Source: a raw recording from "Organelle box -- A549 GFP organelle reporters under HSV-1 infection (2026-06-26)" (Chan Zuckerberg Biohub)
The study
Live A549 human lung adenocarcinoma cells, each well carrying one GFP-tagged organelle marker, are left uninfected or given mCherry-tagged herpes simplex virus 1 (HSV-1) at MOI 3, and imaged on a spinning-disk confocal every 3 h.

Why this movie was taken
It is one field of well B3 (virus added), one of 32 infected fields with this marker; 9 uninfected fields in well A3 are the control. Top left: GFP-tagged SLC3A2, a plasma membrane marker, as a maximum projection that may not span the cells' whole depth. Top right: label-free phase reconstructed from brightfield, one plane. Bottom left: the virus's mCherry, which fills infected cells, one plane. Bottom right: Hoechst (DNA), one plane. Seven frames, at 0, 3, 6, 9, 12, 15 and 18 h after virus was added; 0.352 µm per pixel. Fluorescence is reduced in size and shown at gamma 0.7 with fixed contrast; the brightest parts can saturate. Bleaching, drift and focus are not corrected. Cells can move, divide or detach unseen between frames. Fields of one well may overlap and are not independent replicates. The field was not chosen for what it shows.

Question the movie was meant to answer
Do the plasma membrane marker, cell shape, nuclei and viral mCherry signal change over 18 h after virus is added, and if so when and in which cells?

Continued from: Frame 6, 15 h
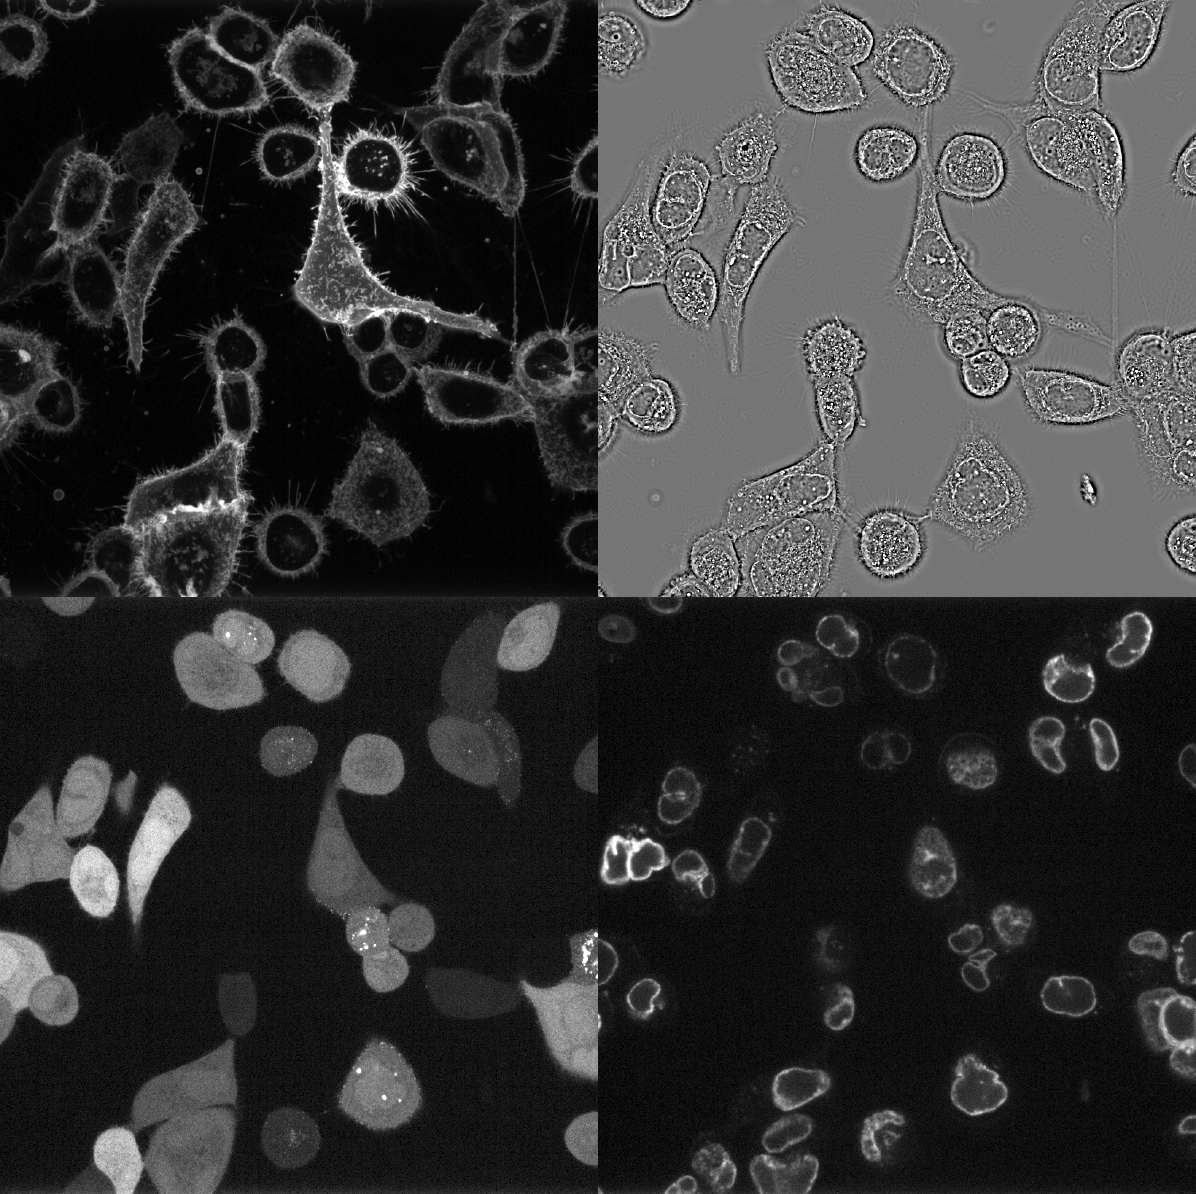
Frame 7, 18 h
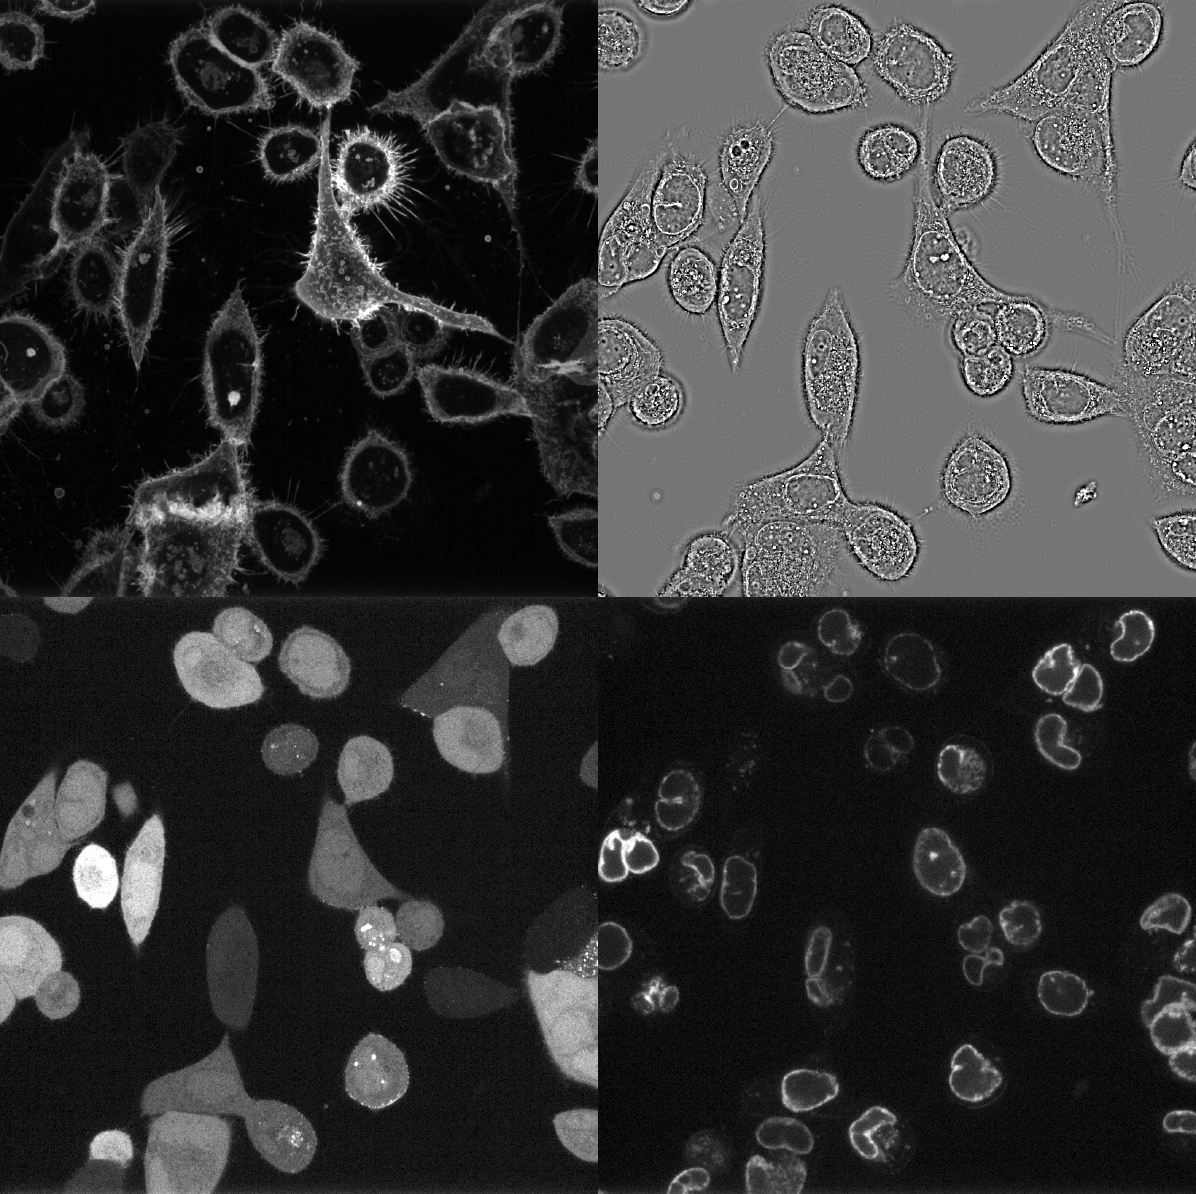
Late in infection, some neighbouring cells appear to be merging. The mCherry-negative scalloped cell and its faint neighbour are replaced by one weakly positive spindle with two nuclear profiles and a bright internal SLC3A2 patch, perhaps internalised border membrane. It is about as large as both cells together, and reporter once confined to the neighbour now fills it. In the upper-right group, a faint flat cell and the narrow cell beside it now form one broad, mCherry-labelled body with two touching nuclei and no clear SLC3A2 border between them. Their mCherry levels were already similar, so mixing cannot be tested, and the brighter cell beside them keeps its border and its own level. HSV-1 glycoproteins can fuse cells, but overlap, a lobed nucleus or unseen movement could look the same, so fusion is probable in the spindle and only possible in the upper group.

Expression still rises unevenly: the upper-right rounded cell and the late lower one brighten, and the lower one now touches its neighbour at a similar mCherry level, with SLC3A2 still between them. The flat positive cell nearby contracts to an oval, so this contraction follows reporter expression. The small left-edge cell's rim-like chromatin breaks into clumps, suggesting nuclear collapse or deep lobing, yet it keeps mCherry. SLC3A2 stays mainly at the surface, with internal patches in several cells and still no clear nuclear rim.

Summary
HSV-1 turns the host nucleus into a site of viral transcription and DNA replication, then uses host membranes for assembly and spread. Here, A549 cells began as a flat, subconfluent sheet with SLC3A2 at surfaces and borders and no mCherry. By 3 h, some contacts had loosened and several cells had rounded without detectable reporter. At 6 h, mCherry became clear in three upper-edge cells, all already rounded, while the sheet opened and retraction fibres appeared. Reporter expression spread unevenly at 9 h and reached most cells by 12–18 h. DNA increasingly formed rims around dim interiors, consistent with replication compartments displacing host chromatin, as described in other infected cells (PMC6832731). Contraction probably combined weakened adhesion with actomyosin pull, but some cells spread again or kept long tails. SLC3A2 remained mainly at the surface, with patches inside some rounded cells from 9–12 h and no clear nuclear rim. By 18 h, one pair of neighbours had probably fused, another possibly, and one nucleus looked collapsed. Most cells remained attached, so the movie shows extensive remodelling but no widespread lysis.

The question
Yes, all four readouts change. Several cells round by 3 h: at the upper cluster, the upper spindle cell, a left-hand cell and the central trio, which was compact from the start. SLC3A2-labelled area falls from about 73% of the field at 0–3 h to 50% at 6 h, 39% at 9 h and 31% at 18 h. mCherry is clear at 6 h in the upper-edge cells and faint in two left-hand cells, clear at 9 h in the left-hand group and at 12 h in the bright SLC3A2 pair. Nuclei brighter at the edge than inside rise from none of those measured at 0 h to about 43% at 6 h and 83% at 18 h, although poorer nuclear focus at 0 h weakens the baseline. SLC3A2 redistributes with cell shape, without a proven change in amount. Rounding precedes visible mCherry in some cells and follows it in others.

Three uninfected fields behave differently: they stay flat and fill to at least 95% coverage, almost never show rimmed nuclei (0–8%), show no mCherry, and keep dividing, whereas no mitotic figure is seen here. A second infected field repeats the retraction, rims and reporter rise. The changes therefore follow virus addition, but a viral gene product and another effect of the inoculum cannot be separated at 3 h, and 3 h gaps limit timing and cell tracking.

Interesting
1. Several cells rounded before reporter detection, including all three that lit up first and one lower cell that rounded by 9 h but was faintly positive only at 15 h. Early viral proteins may alter adhesion before mCherry accumulates, or incoming particles may act directly. The order is moderately certain and uninfected cells at 3 h rounded only around apparent division; the cause is uncertain. Compare with UV-inactivated-virus wells, imaging every 10 min and staining ICP4.

2. The former scalloped cell with its partner, and neighbours at upper right, appear as shared bodies with two nuclear profiles at 18 h. This could be glycoprotein-driven fusion that lets infection spread directly. Confidence is moderate for the first, whose body matches the two cells' combined size and whose reporter fills it, and low for the second. Mix cells carrying different cytoplasmic dyes, and test gB- or gD-blocking antibodies.

3. SLC3A2 patches lie within the outlines of some cells, from 9–12 h in the upper rounded cells and later in the bright sphere and the lower spindle. They could be internalised membrane or retained secretory cargo, but the projection could place surface folds there. Confidence is low. Use z-stacks, surface-only antibody labelling and endosome or Golgi markers.

